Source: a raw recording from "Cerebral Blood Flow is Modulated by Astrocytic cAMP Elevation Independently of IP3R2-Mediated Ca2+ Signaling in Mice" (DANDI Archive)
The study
The authors ask whether a rise in astrocyte cAMP changes brain vessel diameter, and whether that needs calcium release through the IP3 receptor type 2. In test mice, cortical astrocytes express bPAC, a bacterial enzyme that makes cAMP under blue light; astrocyte cAMP, astrocyte calcium or blood plasma is imaged.

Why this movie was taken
It is one of many recordings, from the control group for the bPAC mice, given the same kind of light. Male C57BL/6j mouse, 10 weeks, awake; somatosensory cortex from above, one-photon macroscope. A red astrocyte calcium indicator brightens as calcium rises; vessels are dark and single cells are not resolved. Left: fluorescence, fixed contrast. Right: smoothed change from the first 14 s (mid-grey none, white brighter, black dimmer; -20% to +20%). A blue-light pulse runs from 14.2 to 15.2 s; the even flash then is light leaking into the camera. 150 frames, 0 to 89.4 s, about 0.6 s apart, each averaging 3 raw frames; an excerpt of a longer recording. Motion and bleaching are not corrected; blood volume, movement and bleaching also change brightness. Scale not recorded; the view may be rotated or mirrored.

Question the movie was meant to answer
In a control mouse, does the astrocyte calcium signal or the appearance of the vessels change after a blue-light pulse, and if so when and where?

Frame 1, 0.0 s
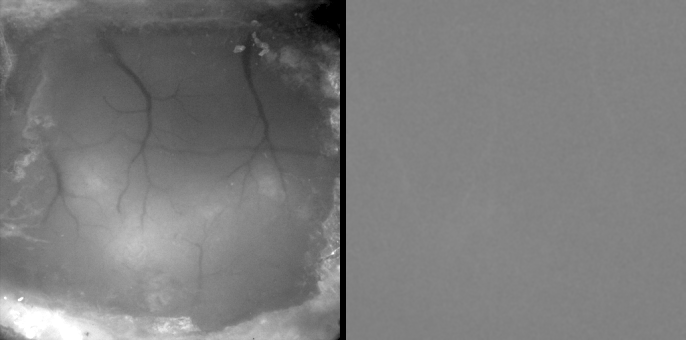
Astrocytes tile the cortex beneath this window, and their endfeet wrap arterioles, capillaries and venules, placing them between active neurons and the blood supply. In other work, astrocyte calcium rises when transmitters such as noradrenaline trigger IP3-driven release from the endoplasmic reticulum, largely through the type 2 IP3 receptor. In an awake mouse, arousal or movement can therefore raise it across wide areas over seconds. The indicator here reports that calcium pooled over many cells. The branching surface vessels appear dark because they contain no indicator and their haemoglobin absorbs light; arteries and veins cannot be told apart securely from this view.

In bPAC mice, blue light would make astrocytes produce cAMP. This control tests what the light does without that intended cAMP rise, through heat, visual arousal or direct effects on the vessels or indicator.

Before the pulse, the cortex is close to its resting reference: the change map is almost uniformly mid-grey, with only very faint paler traces along some vessels, which could come from slight shifts in position or blood volume. The brighter patches in the lower half of the cortex probably reflect uneven indicator expression or illumination, since they are absent from the change map and so are not a calcium event.

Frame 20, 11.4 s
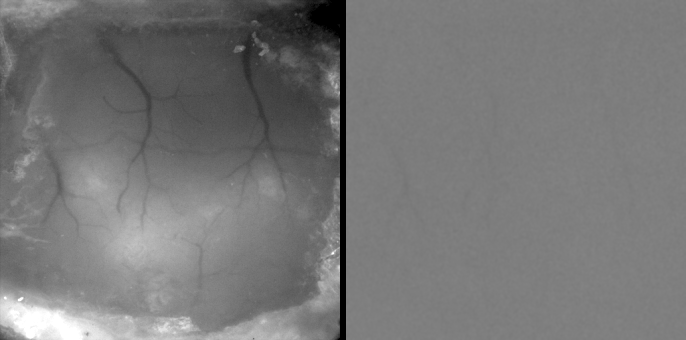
The cortex swings gently around rest before the pulse, most likely with its blood supply and not with astrocyte calcium. Pooled signal dips about 2% below reference at 3.0 s, dips again near 6.6 s, rises to about 2% above at 9.6 s and is back near mid-grey by 11.4 s. None of these changes is sustained. A small calcium fluctuation could contribute to the 9.6 s rise, but the vessels argue for blood.

The trunks turn slightly dark as tissue dims (2.4 s), pale as it brightens (7.8 s) and slightly dark again now, with no clear change in calibre. The thin crossing vessel follows about a second later, dark at 3.0 s and pale by 9.0 s. Defocus or a shift would hit both at once, and the view barely moves, so blood content is probably changing in one vessel after the other. Spontaneous vasomotion on a seconds scale is known in awake mice, and dilated vessels dim the fluorescence of astrocytes around them (PMC11023696). These swings of about 4% from trough to peak arise without blue light, so any response to the pulse must be larger or longer-lasting to stand out.

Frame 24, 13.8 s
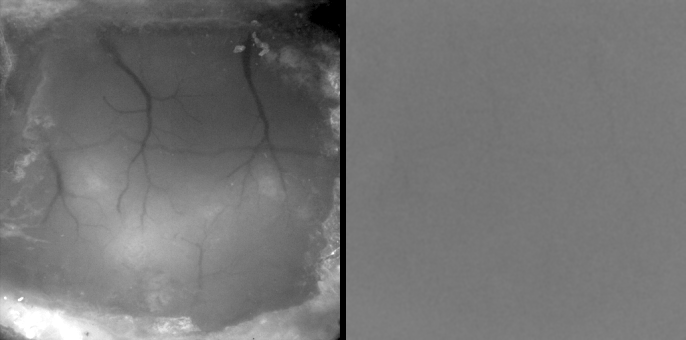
The astrocytes reach the pulse without a calcium rise: the pooled signal instead drifts down slightly across the whole cortex from 13.2 s, and at 13.8 s the change map is about 1.5% below its reference. A dip this small and even has no focus of origin and does not spread, so it does not look like a local calcium event, and it is no deeper than the earlier dips. A little more absorbing blood throughout the tissue is the likeliest cause, though a small fall in resting calcium could contribute.

The dark traces along the long vessels seen at 11.4 s have nearly gone by 12.6 s, then return faintly along the central trunk, its neighbour and the thin crossing vessel at 13.8 s. The view does not measurably move meanwhile, so this flicker, with no visible change in calibre, fits small blood-volume fluctuations better than brain movement or lasting dilation. Because blue light starts only at 14.2 s, this slight dimming belongs to the baseline, and a continued drift afterwards would not by itself be a light response.

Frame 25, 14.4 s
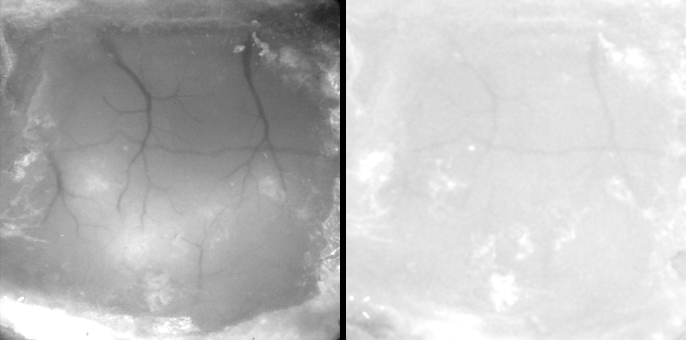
The blue light has reached the cortex, and for its duration astrocyte calcium cannot be read. The whole field jumps by roughly 15% within one frame, including the margins outside the cortex. Pooled astrocyte calcium could not rise so evenly and abruptly; this is the expected light leak, which could hide any real change beneath it.

The vessels keep their course and calibre. They stand out as darker traces because they brighten less than the tissue, probably because haemoglobin absorbs blue light strongly and returns less of it, so this is not dilation or constriction.

The sharp, irregular patches that gain most, over the lower cortex and along the window edge, are probably scattering or autofluorescent meninges or other surface tissue rather than active astrocyte groups. That refines my first note: these textured patches need not reflect indicator expression, although the broader glow still may. Any astrocyte or vessel response must be judged after 15.2 s.

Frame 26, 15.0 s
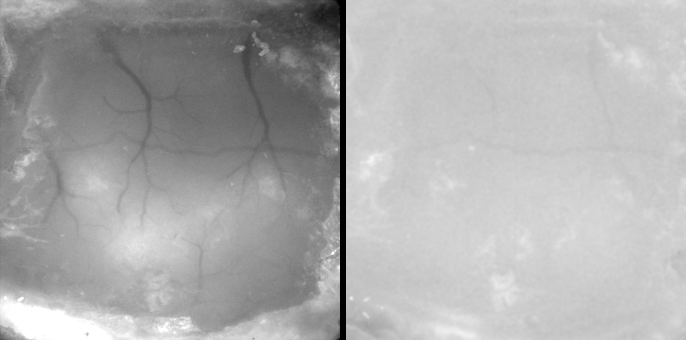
The light leak is fading as the pulse ends, but the cortex dims slightly less than leak alone would predict. The tissue falls from about 15% to about 12% above reference, while the irregular surface patches and window edge, which gained most at 14.4 s, lose a larger share of their gain. If leak were the only source, both should shrink in proportion. Indicator-bearing cortex may therefore hold an extra 1-2%, slightly more beside the small branching vessel.

That could be an early astrocyte calcium rise, but some red indicators, such as jRGECO1a, are known to brighten under blue light without any calcium change (PMC13167472), and either could add so little. Because this frame probably averages across the pulse's end, neither can be confirmed until the light is off.

The vessels keep their calibre. Their dark traces weaken along the thick trunks but persist in the thin crossing vessel, which was already faintly dark before the pulse, so this shows no light-driven dilation.

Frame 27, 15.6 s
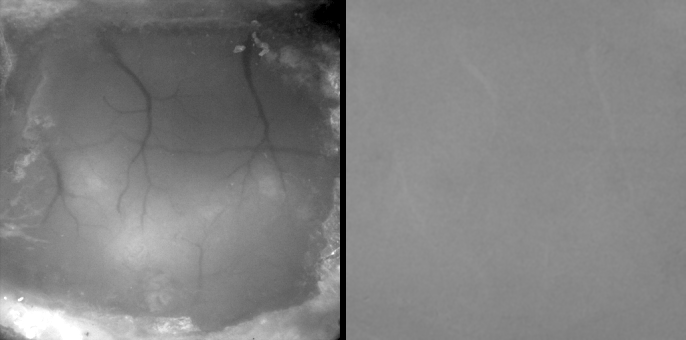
With the blue light off, the cortex returns almost to its resting signal, so nearly all of the flash was leak and not astrocyte calcium. Tissue falls from about 12% to about 2% above reference within one frame, faster than a large pooled calcium rise would be expected to clear. The irregular surface patches vanish from the change map, confirming that they were light-driven and not active astrocyte groups.

The small remainder sits about 3% above the slight dip just before the pulse. It is broad but not even: cortex beside the small branching vessel and around the central trunk keeps most, the reverse of the flash, which favoured the surface patches. That fits the start of an astrocyte calcium rise better than lingering leak, although it is still close to the size of the 9.6 s fluctuation.

The thick trunks now appear paler than the tissue, about twice as strongly as at any time before the pulse, with no measurable calibre change. The whole view, rim included, also shifts by a barely measurable amount, which the baseline swings did not show. The mouse may therefore have moved; less absorbing blood in the trunks is possible too. Neither requires constriction.

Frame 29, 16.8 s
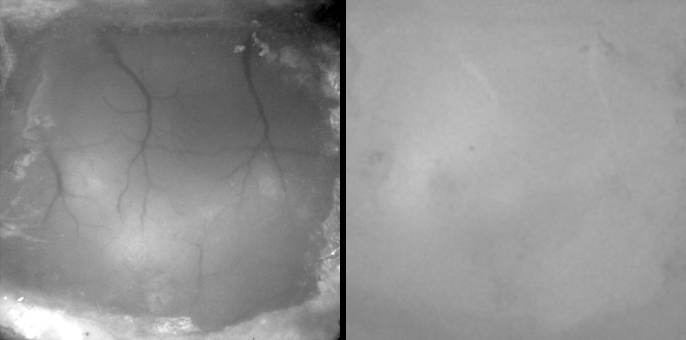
The astrocytes now appear to be raising their calcium, about 1-2 s after the blue light came on and while it is off. Pooled signal climbs from about 2% above reference at 15.6 s to about 4% at 16.2 s and 6% at 16.8 s, reaching perhaps 9% in the cortex around the small branching vessel at one side. Light leak or indicator photoactivation should fade after the pulse, not grow, and the irregular surface patches that gained most in the flash now lag behind the tissue. Less absorbing blood could add a little, but hardly this broad, uneven rise.

Without bPAC, arousal is the likeliest cause: in other work, startle releases noradrenaline across cortex and raises astrocyte calcium (PMC6981284). The view remains very slightly displaced from 15.6 s, as if the mouse had moved. Whether the flash startled it is open, because in three other awake control recordings, one from this mouse, the same pulse was not followed by such a rise within 7 s, although each had just had a spontaneous one. A spontaneous arousal is therefore a serious alternative.

The cortex brightens nearly together, without a clear travelling front. The thick trunks remain paler than tissue, with no visible calibre change.

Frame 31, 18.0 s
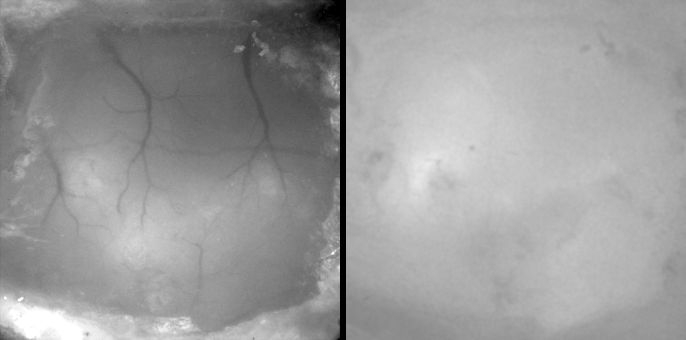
The astrocytes keep raising their calcium almost 3 s after the light ended, so this is now a sustained response rather than baseline flicker. Pooled signal climbs steadily from about 6% above reference at 16.8 s to roughly 8% and then 9-10% across much of the cortex, and to about 15% beside the small branching vessel. The lower central cortex lags at about 6-7%. Continued growth after the light is off further weakens leak or photoactivation as the cause and fits IP3-driven release, probably under widespread noradrenaline. The leading region strengthens in place without sending out a front, perhaps because its astrocytes respond more strongly or because static background dilutes its percentage change less. The textured patch beside it lags, probably because static surface fluorescence dilutes its change.

The pale traces fade along the lower central trunk and its neighbour by 18.0 s, but the upper central trunk stays paler than the tissue. A uniform focus change or scattered light from brightening tissue should not separate two stretches of the same vessel so clearly, so local blood content may differ. No calibre change is visible.

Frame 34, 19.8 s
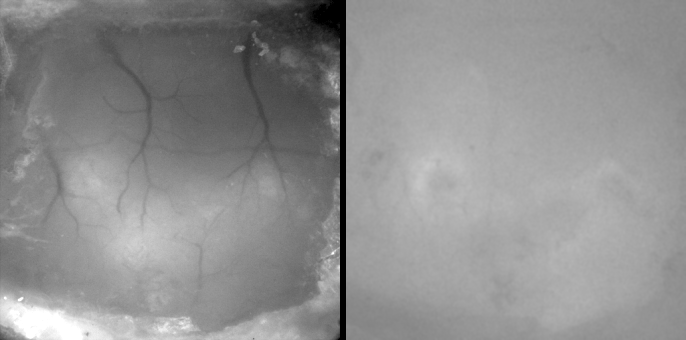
The astrocyte calcium response has peaked and is now subsiding, about 4-5 s after the blue light came on. Pooled signal holds near 9-10% through 18.6 s, eases to about 8% at 19.2 s, then drops to roughly 5-7% above reference by 19.8 s. Cells would do this by closing their IP3 receptors and pumping calcium back into the endoplasmic reticulum, so what I called sustained at 18.0 s is better read as a transient.

The decline is uneven: the upper cortex falls about half a second ahead, while the lower cortex on the side away from the small branching vessel keeps more. The leading region beside that vessel falls from about 15% to 8-9% but remains the brightest, without a retreating front.

Incoming blood could exaggerate the fall by absorbing light, as arousal often raises cortical blood flow. The central trunk's lower branches do stand out more darkly at 19.8 s while its upper part is still pale, which a focus change alone would not explain; no vessel visibly changes calibre.

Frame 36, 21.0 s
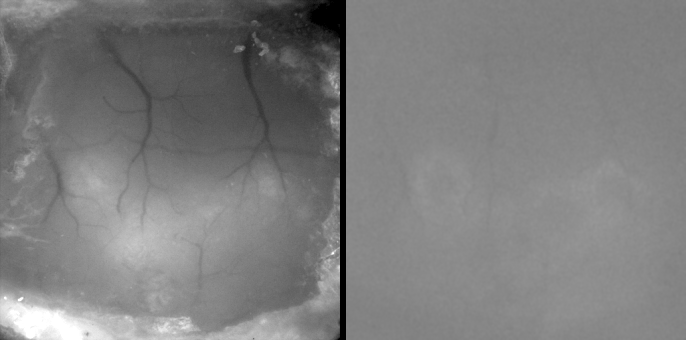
The astrocytes have almost finished their calcium transient, about 6-7 s after the blue light came on. Pooled signal falls from roughly 5-6% above reference at 19.8 s to about 3% at 20.4 s and 1-2% at 21.0 s. This fast loss fits calcium being pumped back into stores or out of the cells, although absorbing blood may exaggerate it.

The remaining excess, only 2-3%, lies in the lower cortex and in two faint rings around patches that are bright at rest. The rings fade in place, without a travelling front. Their weaker centres may be heavily labelled sites where high resting fluorescence dilutes the percentage change, an alternative to surface fluorescence.

The central trunk, pale just after the pulse, now leaves a thin dark trace, fainter in the neighbouring trunk. This could reflect more blood or slight dilation trailing the calcium peak, but similar traces at 11.4 s preceded the light, and no calibre change is visible.

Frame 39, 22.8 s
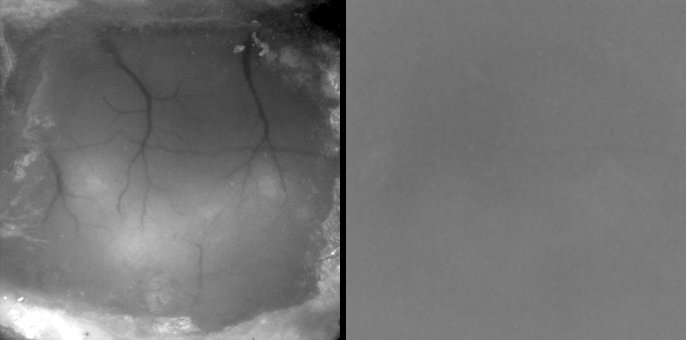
The astrocytes have finished their calcium transient, and the pooled signal now dips slightly below its starting level. It passes through the reference at about 21.6 s and reaches roughly 2% below it by 22.8 s, with the last faint rings gone by 22.2 s. The fall is slowing, as expected when calcium nears rest.

The dip is deepest, about 3%, in the upper cortex around and beside the central trunk, and the window margins dim less. Uniform bleaching would not produce that pattern. More blood in the tissue, absorbing light after arousal, is a likely cause; in other work such blood-volume responses do follow arousal by seconds. Calcium briefly below rest is also possible, and since the cortex was already about 1% low at 13.8 s, the true undershoot is small.

The central trunk loses its dark trace while the thin crossing vessel regains one. This weakens my suggestion at 21.0 s that the trunk was dilating, and no vessel visibly changes calibre.

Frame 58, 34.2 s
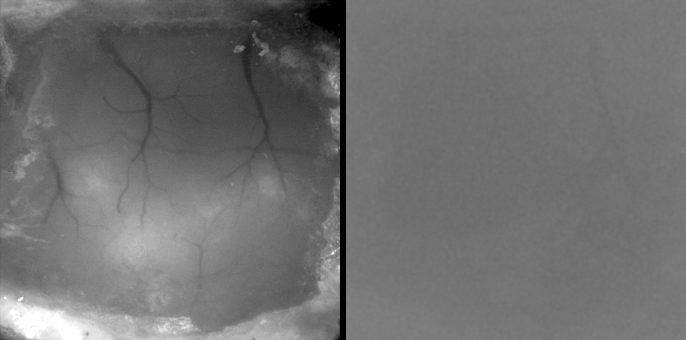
The astrocytes are back at rest, with no second calcium rise during this interval. The pooled signal dips further, to about 3% below reference by 25.8 s and 3-4% in the upper cortex, then recovers to within 1% by 28.8 s. That reversal rules out bleaching as the main cause. The low point lies only about 1% below the 3.0 s dip before the light, so little of it need be a calcium undershoot; a temporary increase in absorbing blood after arousal fits, and this indicator alone cannot separate the two.

From 28.8 s the tissue only fluctuates, dimming at 30.6 s, recovering at 32.4 s and ending about 2% low. These small, broad swings extend partly into the window margins and resemble those before the pulse. The view stays still, so blood volume is the likelier cause.

The upper central trunk is pale through the dip and recovery, dark at 30.6 s, pale again at 32.4 s and neutral now, its lower part faintly dark. The crossing vessel is pale at 28.8-30.6 s, out of step with the trunk. Such alternation without visible calibre change suggests blood-volume flicker, with no sustained dilation.

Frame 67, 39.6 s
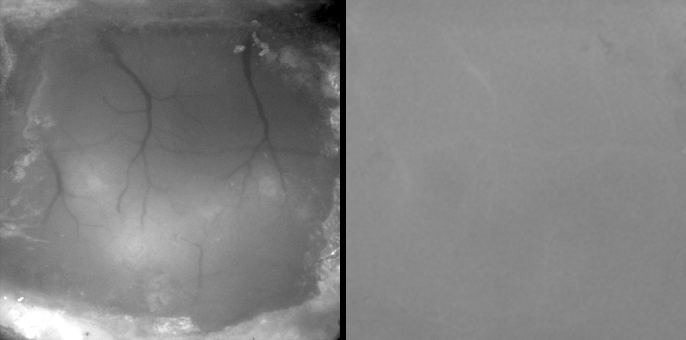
The cortex leaves its slightly low resting level and brightens, possibly at the start of a second, spontaneous astrocyte calcium rise. Pooled signal stays about 2-3% below reference until 36.0 s, creeps up through 38.4 s, then climbs more quickly to about 2% above it at 39.6 s. Some 25 s after the pulse, this is too late to be a direct light effect. A new bout of arousal or movement is a likelier trigger: behaviour is not shown, but the whole view shifts by a barely measurable amount from about 39 s, as it did just after the pulse.

The upper central trunk, the small branching vessel and, faintly, the crossing vessel turn paler than the tissue. Less absorbing blood, or slight narrowing too small to see, would do this and would also brighten the tissue around them. The dark marks at the window's upper edge lie on the fixed specks themselves, as in the post-pulse rise, because static fluorescence dilutes their percentage gain; the slight shift may add to them.

As after the pulse, the upper cortex and the cortex beside the small branching vessel gain slightly more than the lower centre. At this size, only continued growth would make calcium the better explanation.

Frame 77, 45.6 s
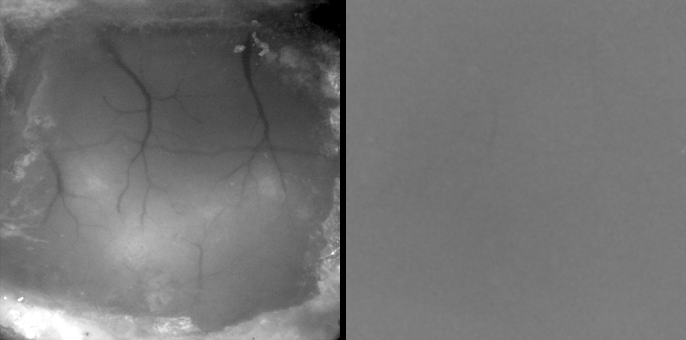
The astrocytes probably go through a second, smaller calcium transient with no blue light to trigger it. Pooled signal keeps growing from about 2% above reference at 39.6 s to roughly 4% at 41.4-42.6 s, then falls through reference near 44.4 s to about 2% below it by 45.6 s. The continued growth I asked for has come, and the pattern resembles the post-pulse response: cortex around the central trunk and beside the small branching vessel gains most, while the resting-bright patch between them lags. Measured from the low level it started at, this rise is about 60% as large as the first. Blood volume could still contribute, but spontaneous arousal is a plausible trigger, and the slight shift of the view fades by 42 s, before tissue dims.

The central trunk's pale trace fades, and a thin dark one appears along its middle from 43.8 s as tissue dims. The same order followed the first transient and the smaller swing before the pulse, so blood inflow or slight dilation deserves renewed weight, although calibre does not visibly change.

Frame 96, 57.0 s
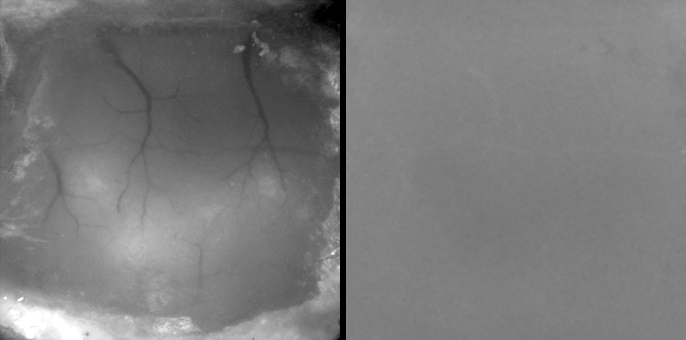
The astrocytes settle after the second rise. The pooled signal rests about 2% below reference from 46 to 52 s, sinks to nearly 4% below at 53.4-55.2 s, and then the cortex brightens again by 57.0 s. This dip is slightly deeper than the one after the light, though the preceding rise was only about 60% as large, and its low point comes later. Calcium undershoot scaled to the transient therefore explains it poorly; slow blood-volume changes over slight bleaching fit better, since each low point since the baseline has been a little deeper.

At 57.0 s the upper cortex is just above reference while the resting-bright lower centre is just below. The upper central trunk and crossing vessel turn faintly pale, and the whole view again shifts by a barely measurable amount, as near 39 s. The fixed specks at the window edge look dark once more, mainly because they brighten less than the tissue. Less absorbing blood could explain the paling, perhaps with renewed arousal and movement; a third calcium rise would need further growth. The trunk's dark trace is gone by 49.2 s without visible calibre change, so it was not sustained dilation.

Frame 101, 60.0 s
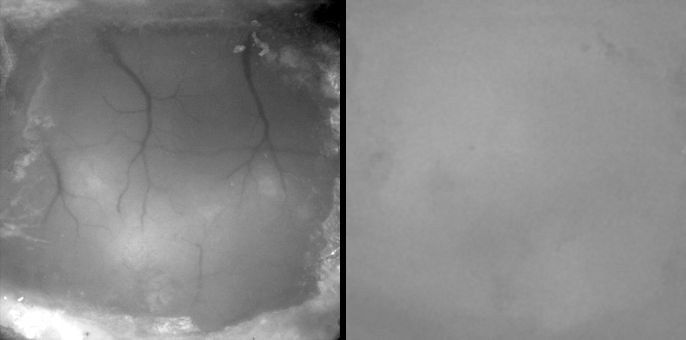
The astrocytes probably begin a third calcium rise, again without blue light. The further growth I asked for at 57.0 s has come: the pooled signal climbs slowly through 58.8 s, then faster, reaching roughly 5% above reference by 60.0 s around the central trunk and toward the small branching vessel, and about 3% in the lower centre. The resting-bright patch beside that small vessel and the textured surface patches at the window edge lag, as in both earlier transients, so the indicator-bearing tissue is changing more than static surface fluorescence. A new arousal bout is a plausible trigger, because the slight shift of the view persists until 59.4 s. Falling blood volume may contribute.

The faint pale traces along the upper trunk and crossing vessel weaken as the tissue brightens, and a tiny dark spot appears near where they meet. The same spot shone in the blue flash and looked dark in the first transient, so it is a static fluorescent speck that does not share the rise, not a local blood change. No vessel visibly changes calibre. Recurring rises like these make it harder to credit the first one to the light.

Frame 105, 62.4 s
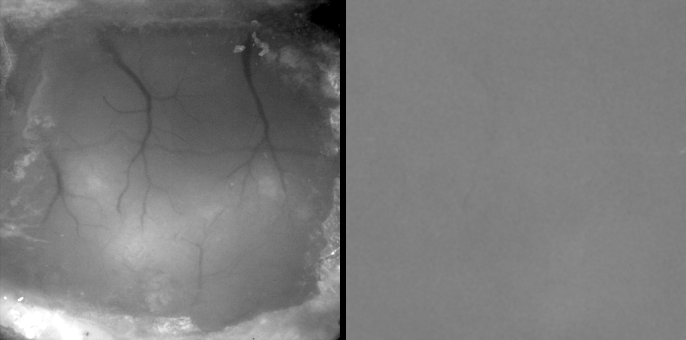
The astrocytes complete a third, brief calcium transient, assuming calcium drives most of this signal. Pooled signal around the central trunk holds near 5% above reference through 60.6 s, eases to about 4% by 61.2 s, then falls to roughly 2% and finally to reference by 62.4 s. As after the light, the upper cortex loses its excess first, while the lower cortex away from the small branching vessel keeps slightly more. Pumping calcium into stores could produce this fall, probably helped by blood entering the tissue.

The dark marks on the fixed specks and the tiny dark spot fade in step with the tissue, as expected of static fluorescence that the transient had outshone. The slight shift of the view is over by 60.6 s, before the signal falls. Movement therefore accompanied the rise, which fits an arousal bout, but it did not pace the decline.

The central trunk gains a thin dark trace, faint by 61.2 s and reaching a lower branch by 62.4 s. This order has now followed all three rises and smaller swings too, strengthening the case for blood inflow or slight dilation, but calibre shows no visible change.

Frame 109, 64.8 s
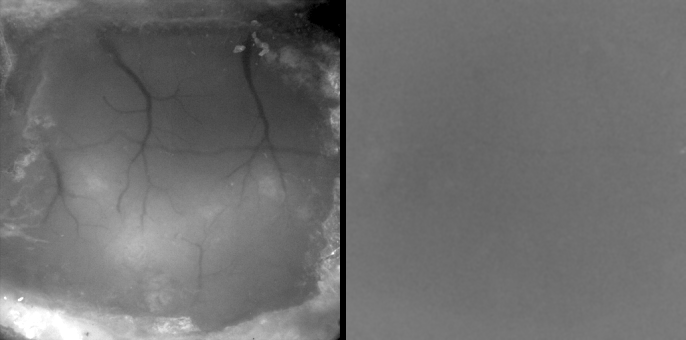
The cortex passes straight from its third transient into another dip, with the pooled signal falling from about reference at 62.4 s to roughly 3% below it by 64.8 s, more slowly towards the end. The dip is deepest between the central trunk and the small branching vessel, while the window margins dim less, so bleaching alone does not explain it. All three rises are now followed by dips of similar depth despite their unequal size, which fits slow blood-volume changes, perhaps over slight bleaching, better than calcium undershoot, though resting calcium could contribute.

The central trunk's dark trace is clearest at 63.0 s, then almost vanishes as the crossing vessel darkens from 63.6 s. The same handover accompanied the first dip and, more faintly, the dip at 2.4-3.0 s before any light. The view does not measurably move, so blood filling one vessel before the other, perhaps an artery before a vein, is the better explanation. With no visible calibre change and the trace lasting only a few seconds, the trunk shows no sustained dilation.

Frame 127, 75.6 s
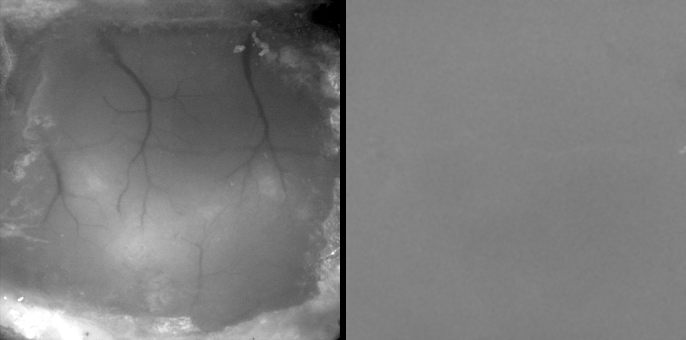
The cortex stays in its post-transient dip for several seconds, then recovers, perhaps towards a fourth rise. Pooled astrocyte signal sinks to nearly 4% below reference by 67.2 s, recovers briefly to about 2.5% below at 69.0 s and sinks again to 4% below at 71.4 s. It then climbs quickly to 1-2% below by 73.8 s and to reference or just above by 75.6 s. The upper cortex leads, and the lower centre ends just below reference. These reversals again argue against bleaching as the main cause; they could mean blood leaving the tissue, renewed calcium release or both, and only further growth would favour calcium.

At 73.8 s the central trunk, its lower branches and the small branching vessel turn pale while the tissue is still below reference, so scattered light from brightening tissue cannot explain it. Less blood or slight narrowing fits, although a brief, very slight shift of the view at 73.2 s may contribute, and no calibre change is visible. The trunk trace is gone by 75.6 s, when the crossing vessel is faintly pale, again following about a second later. Paling also came early at 39.6 and 57.0 s, so falling blood volume probably contributes to how these later rises begin.

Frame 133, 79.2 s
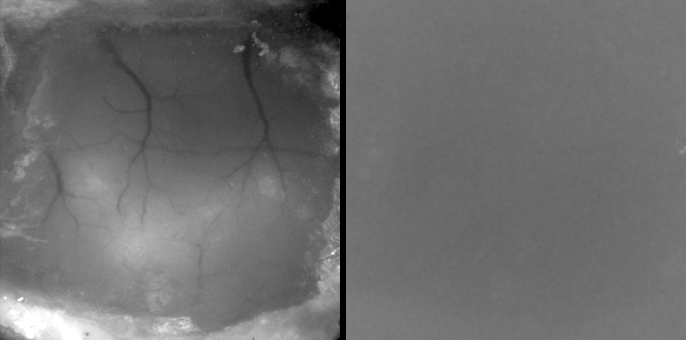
The cortex ends its latest rise at reference and dims again, so no clear fourth astrocyte transient develops. The signal slips just below reference by 76.8 s, falls faster between 77.4 and 78.6 s, and slows near 3% below by 79.2 s. The dip is deepest in the central cortex, while the window margins dim less, so bleaching alone does not explain it.

Counted from the low level it left, the rise was still about 4%, no bigger than the swing at 9.6 s before any light. A small calcium contribution therefore cannot be excluded, and the dip is best read as a return to the same low level, not as an undershoot. A slow swing in absorbing blood, such as the vasomotion known in awake cortex, is a likely cause of both.

The thin crossing vessel fits this: its faint pale trace fades and turns weakly dark by about 79 s, when its course also looks more distinct. More blood could do that, as could slight refocusing; the trunks show no visible calibre change.

